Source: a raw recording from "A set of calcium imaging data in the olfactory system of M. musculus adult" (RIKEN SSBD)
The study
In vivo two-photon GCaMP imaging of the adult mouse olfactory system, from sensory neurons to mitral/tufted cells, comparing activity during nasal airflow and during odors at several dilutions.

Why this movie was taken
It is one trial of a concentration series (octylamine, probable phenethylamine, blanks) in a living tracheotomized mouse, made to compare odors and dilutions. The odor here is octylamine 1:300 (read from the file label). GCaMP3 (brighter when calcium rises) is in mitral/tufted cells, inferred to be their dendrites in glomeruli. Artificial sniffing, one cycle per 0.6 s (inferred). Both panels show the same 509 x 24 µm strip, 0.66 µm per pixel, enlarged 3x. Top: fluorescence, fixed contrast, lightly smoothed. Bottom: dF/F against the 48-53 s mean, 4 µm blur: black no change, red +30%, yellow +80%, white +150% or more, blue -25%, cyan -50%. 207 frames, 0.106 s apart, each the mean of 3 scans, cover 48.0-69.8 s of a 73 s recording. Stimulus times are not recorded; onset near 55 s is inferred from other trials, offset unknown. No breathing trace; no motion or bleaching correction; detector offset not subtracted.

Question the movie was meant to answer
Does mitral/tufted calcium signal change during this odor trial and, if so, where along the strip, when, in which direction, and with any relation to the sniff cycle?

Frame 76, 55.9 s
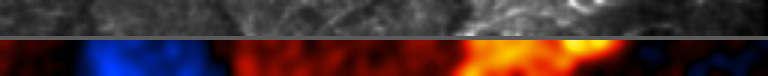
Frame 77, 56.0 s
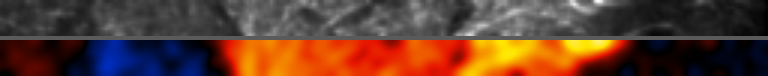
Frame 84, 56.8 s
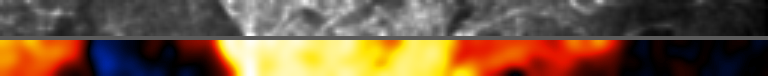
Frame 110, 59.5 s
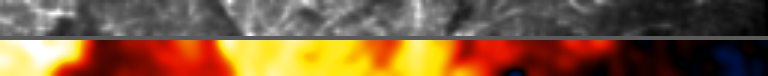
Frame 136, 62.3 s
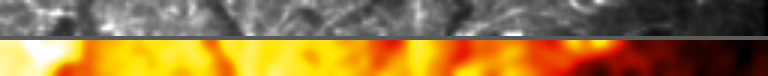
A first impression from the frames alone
The same tufts switch from suppression to strong excitation in steps locked to the sniff. Seen: GCaMP3 falls to about -17% at 55.8 s, then successive peaks climb from about -3% (56.8 s) to +86% (61.5 s), with troughs rising too. Before odor this patch had the largest sniff swing. Established knowledge: periglomerular and short-axon inhibition can act before or against sensory drive. Inference: fast inhibition may be overtaken by facilitating or accumulating input, so each sniff reports a different sign for the same odor. A single rebound burst would not give a ramp over about eight sniffs.

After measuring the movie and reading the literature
Smell first quiets a glomerulus, then excites it
In one mouse, in both trials of one smell (two strengths, one trial each), the output-cell branches of one olfactory glomerulus first went quiet for seconds and then became strongly active while the smell was probably still on; the switch came about two seconds later in the weaker trial.

What cannot be tested comes first: no condition was repeated, nothing reports sensory input or inhibition, and sniff rate is fixed. The switch is seen; its cause is not.

The reader's observation is real. The patch falls to -17% at 55.83 s and climbs to +86% at 61.55 s, about the probable odor end, having crossed zero well before. Nearly all sampled pixels do both, though individual tufts are not resolved. The full sequence occurs in 2 of 2 octylamine trials; the dip in 4 of 4 odor trials; a strong rise during odor in 0 of 2 Pna trials; neither in the blank.

Processing could shape but not create this. Each frame averages three scans and the 4 µm blur mixes neighbours; sniff averaging blurs onsets, so I timed onsets without it. The 48-53 s baseline is flat against the dip. Neighbour spill moves the crossing by up to 1.6 s, yet the 1:900 trial is later by about 1.5-1.9 s under every correction. By 61 s the patch interior exceeds its bordering gaps, so the late rise is its own. Fine structure is kept, although a slight dimming of the gap leaves a small focus or spill contribution possible.

The interpretation needs trimming. Sniffs do not report different signs. Airflow alone drives a 0.6 s ripple here before odor; in the dip it shrinks to about a third, then regrows to about 1.5 times, with a phase shift but no inversion. What changes sign is the slow mean. The 'steps' are that ripple on a ramp, and whether the ramp counts sniffs or seconds is unknown.

I favour inhibition from early glomeruli, overtaken by this glomerulus's own late drive. The patch falls in the very frame in which the right glomerulus rises, 4 of 4 trials. Three measurements weaken this: shared odor arrival would give the same timing; dip depth does not follow the right glomerulus; and the middle domain, though it also falls in 2 of 2 Pna trials, stays clearly low in only one. Suppression already present in sensory neurons remains a serious rival.

Each piece is in print: slow and biphasic MT drive with dose-recruited slow rises (Moran et al., PMC8059884), suppressed-to-excited glomeruli across doses, and suppression of late glomeruli by early ones. What is left is the crossing within one presentation and its delay in the more dilute trial. The likely source paper was not available. One glomerulus, one mouse, one trial per dose: a clean example of a known kind. Repeats at several dilutions and two sniff rates, with glutamate or axon imaging, would decide it.

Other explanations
1. Suppression begins in the sensory neurons or as loss of glutamate, with slow odor build-up in the nose. For: same-frame onset, dip depth not following the right glomerulus, octylamine signals outlasting the probable odor end, and MT suppression nearly always matched by glutamate suppression in Moran et al.. Against: in another study suppressive MT responses survive GABA-B block and vanish with APV+NBQX. About 35%.
2. Light from neighbours makes the rise. It advances the crossing by up to about 1.6 s but cannot give an interior maximum that grows while the middle domain falls. Under 5% for the whole rise.
3. Focus or motion. Against: signs opposite side by side, no shift, structure kept, absent in blank. The dark gap also reads 0.97 (1:300) and 0.91 (1:900) of baseline in the dip, so some spill or a small z component remains possible. About 5%.
4. Rebound from inhibition. Pna 1:900 recovers to baseline without rebound during odor; the octylamine rise lasts about ten sniffs. About 5%. (Rises at about 61 s in Pna could be rebound or off-responses.)
5. Sniff-counted facilitation. Not separable from elapsed time at one sniff rate with slow GCaMP3.

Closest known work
Nearest: PMC8059884 (Moran et al. 2021; passages opened). Same: MT and glutamate signals over repeated inhalations include suppressive, biphasic (3.5% of glutamate pairs) and slowly facilitating responses, and higher concentration recruits slowly rising responses in weakly responsive glomeruli. Left as new: suppression crossing to strong excitation within one odor presentation, later in the more dilute trial (1 pair of trials).
PMC11908152 (2025 preprint; passages opened): MT glomeruli suppressed at low and excited at high concentration (DI); across doses in a 1.2 s window, not in time.
PMC12236928 (preprint; passages opened): MT cells of later glomeruli suppressed by earlier ones; within-sniff, no slow reversal.
PMC8578712 (passages opened): suppressive MT tuft calcium responses, removed by APV+NBQX.
PMC5890244 (passages opened): sister MT cells differ in first-response sign; single cells.
PMC3610170 (passages opened): MT dynamics and sniffing; no such switch in passages read.

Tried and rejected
Sniff response changing sign: rejected, the ripple never inverts. Separate suppressed and excited pixels: rejected at this resolution; the crossing gradient, 57.1 s at right to 58.5 s at left, is partly spill. Dip as a chance trough: rejected, 0 baseline false detections. Dip scaled to the right glomerulus: not supported. Regression on neighbours (R2 0.69, 0.72) uninformative, as smooth curves correlate by default. Drift, duplicate frames, saturation: not found. Small z shifts and trial-to-trial variance: not testable.

